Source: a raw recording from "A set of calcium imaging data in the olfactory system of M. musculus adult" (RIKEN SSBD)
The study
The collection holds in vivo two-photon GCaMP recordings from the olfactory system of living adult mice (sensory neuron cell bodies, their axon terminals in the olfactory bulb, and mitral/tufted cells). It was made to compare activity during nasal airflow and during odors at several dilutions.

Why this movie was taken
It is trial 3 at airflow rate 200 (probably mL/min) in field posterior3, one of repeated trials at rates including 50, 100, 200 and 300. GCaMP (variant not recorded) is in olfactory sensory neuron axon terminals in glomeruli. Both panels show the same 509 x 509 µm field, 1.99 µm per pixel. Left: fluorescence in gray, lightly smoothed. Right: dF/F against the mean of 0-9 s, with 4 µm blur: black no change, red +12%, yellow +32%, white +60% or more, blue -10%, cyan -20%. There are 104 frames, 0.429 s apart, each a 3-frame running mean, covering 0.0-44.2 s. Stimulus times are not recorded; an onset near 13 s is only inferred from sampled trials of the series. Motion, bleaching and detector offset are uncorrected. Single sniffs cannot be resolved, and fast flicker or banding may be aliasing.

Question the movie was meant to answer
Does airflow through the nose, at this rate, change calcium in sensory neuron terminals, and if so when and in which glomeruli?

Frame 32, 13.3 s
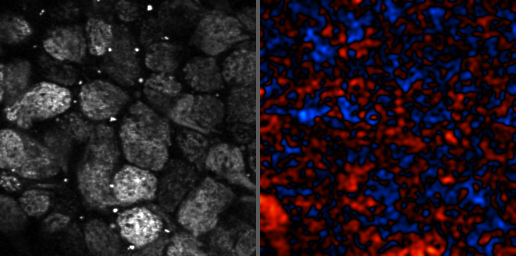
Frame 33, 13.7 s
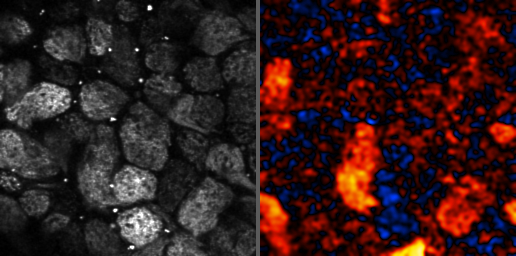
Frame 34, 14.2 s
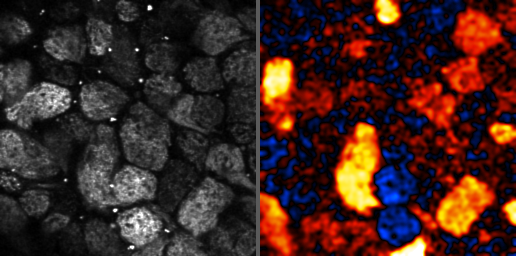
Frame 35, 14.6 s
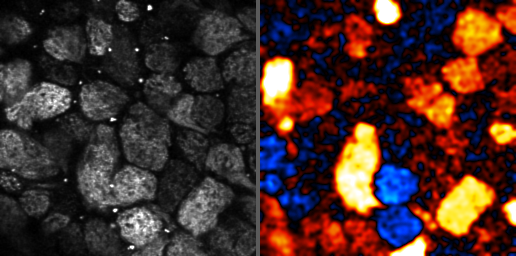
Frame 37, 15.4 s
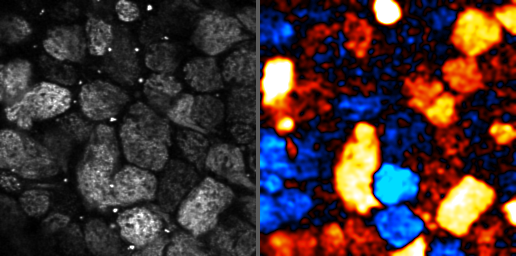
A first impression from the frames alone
Whole-glomerulus input reverses sign within about two seconds. Seen: calcium is about +10% at 13.3 s, +20% near 14.2 s, +8% at 14.6 s and -11% at 15.4 s. It then goes to the scale limit and stays suppressed for more than 10 s. Inference: because each frame is a three-frame mean, values of 10, 16, 20 and 8% imply, if rest was zero, a first raw sample near 30% followed by a steep fall, so the real excitation may be very brief, perhaps one or two breaths. The earlier comparison notes report that it stays excited at rate 50 and reverses in the other trials at this rate, so sign may depend on flow rate. Adaptation alone should not cross baseline. Possible causes are loss of tonic firing, terminal inhibition, or an excitatory and an inhibitory trace odorant arriving at different times.

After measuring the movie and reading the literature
Stronger nasal airflow flips one smell input's sign
In one smell-input cluster, apparently from one mouse, the start of nasal airflow caused a brief rise in activity in 6 of 6 recordings, but the activity then stayed raised in 2 of 2 recordings at gentler flow and fell below rest in 4 of 4 at stronger flow; the cause was not tested.

What cannot be tested comes first. These recordings hold no spikes, cell bodies, flow trace or filtered-air control, so the cause of the effect is open. The effect rests on one glomerulus, blurred and cut by the image edge, in apparently one mouse. Only rate 200 has repeats.

A glomerulus collects the axons of one receptor type, so its calcium shows how strongly that receptor type drives the brain. In this one, airflow onset gave a brief excitation in 6 of 6 movies. In the main movie calcium rose to +20% at 14.2 s, crossed zero near 15 s and fell close to the display limit of -20%, against a baseline SD of 0.7%. Undoing the three-frame mean leaves about 1.3 s of excitation. Averaging cannot create the negative phase, and tissue drift is small.

The phase that follows depends on rate. Gray-panel change during the plateau, from a region drawn without reference to the response, was +56% at 50, +31% at 100, -60, -59 and -53% at 200, and -61% at 300. The sustained phase was thus positive in 2 of 2 movies at low rate and negative in 4 of 4 at high rate, with either of two baselines. Percentages on this panel are inflated by the display black level, but signs agree with the colour panel. Across the field only this one region flips from up to down; five stay up and six stay down at every rate. It is a local exception, not a rule.

My preferred reading, about 40%, is inference: these neurons fire at rest, and stronger drive makes them burst and then stop spiking, so calcium drops below rest. Sodium-channel inactivation is discussed for mouse sensory axons at high odor concentration. Rebound at 100 and later recovery at 300 fit. Three results do not help it: at 50 the signal sags and then grows again; onset peaks vary from 47 to 92% within rate 200; and recovery at 200 is no slower than in some simply suppressed regions. Opposing excitatory and inhibitory stimuli, one perhaps a trace odorant, fit nearly as well. Presynaptic inhibition remains possible, although suppressed area elsewhere does not grow with excited area. 'Mechanosensory' is not shown.

The nearest opened paper, PMC8059884, finds biphasic glomerular glutamate responses to odor in 3.5% of pairs and stronger adaptation at higher concentration. What remains new is the rate-dependent sign of a sustained airflow response in sensory terminals. The likely source paper, Iwata et al. 2017, was not readable, and its Figure 1D may plot this field. I score it as a well-measured new case of a known kind.

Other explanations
1. Two opposing inputs to the same neurons: excitation plus a flow-graded inhibitory odorant or mechanical effect, about 28%. For: the dip and regrowth at 50, sag and rebound at 100; six other regions of over 120 px are suppressed at all four rates without prior excitation. Against: needs two stimuli; recovery at 300 (15 s) exceeds that of the suppressed regions (2.6-7.3 s).

2. Presynaptic inhibition in the bulb, about 20%. For: excited area grows with rate (0.02, 0.09, 0.24-0.26, 0.31) alongside the flip. Against: suppressed area stays 0.13-0.17, so field-wide lateral inhibition is not evident; local inhibition is untested.

3. Two structures overlapping in depth, about 7%. For: blurred and cut by the image edge; bottom blocks differ; early and late maps, though opposite, are not identical (r -0.50 to -0.70). Against: 92-93% of the mask goes both ways in 200_3, 200_2 and 300_2, and 89% in 200_4.

4. Motion, focus, averaging or aliasing, about 3%. Against: small drift, stable neighbours, 4 of 4 repeats and 0 of 2 at low rate. A sub-resolution focus change was not measured directly.

The first reader's 'adaptation alone should not cross baseline' holds only if resting firing persists. The remaining 2% is unassigned.

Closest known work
Nearest: PMC8059884 (opened). Mouse glomerular glutamate responses to odor; 3.5% (26/748) of glomerulus-odor pairs biphasic; higher concentration can turn sustained responses into strongly adapting ones. Same: rare biphasic glomerular input, strength changes dynamics. Differs: odor, and glutamate on mitral/tufted dendrites. Left as new: in sensory terminals, with nasal airflow, the sustained phase of one glomerulus changes sign between two rates while onset excitation remains.

PMC6045664 (opened): Ano2 limits sensory spiking through sodium-channel inactivation at high odor. Candidate mechanism; no below-rest reversal in passages read.

PMC6768483 (opened): clean air and vacuum rates change a sensory glomerulus's amplitude; mild dorsal suppression at intermediate pressure changes. Differs: no reversal within a glomerulus in passages read.

PMC13116878 (opened): basal glomerular activity partly from spontaneous and airflow-evoked sensory firing.

PMC7335155 (opened): antagonism and inhibitory responses in sensory axons and cell bodies; odor only.

PMC3027679 (opened): flow rate reshapes rat mitral/tufted activity.

PMC7378796, PMC8270923 (opened): respiration locking; homogeneous presynaptic calcium in frog. PMC4299258, PMC2566846 not available.

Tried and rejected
Motion: at most 0.4 px in any movie. Circular ROI: repeated with a response-independent rectangle, same signs. Baseline choice: pre-onset baseline gives the same signs in 6 of 6. Black clipping in gray: 0%. Resting brightness: 200_4 and 100_2 have equal mask baseline (9.3) but opposite late signs. Spill from the glomerulus below: it rises more slowly and stays up through flow. General field property: the flip from up to down occurs in one region only (603 px) and the opposite flip in none over 120 px; five regions stay up and six stay down at all four rates. This same search finds the visible sustained cases, so it is not blind. A 27 px edge patch was also biphasic at 200 but too small to judge. True time lead over other glomeruli: not established. Filtered air, sniff and spike tests: not possible here.

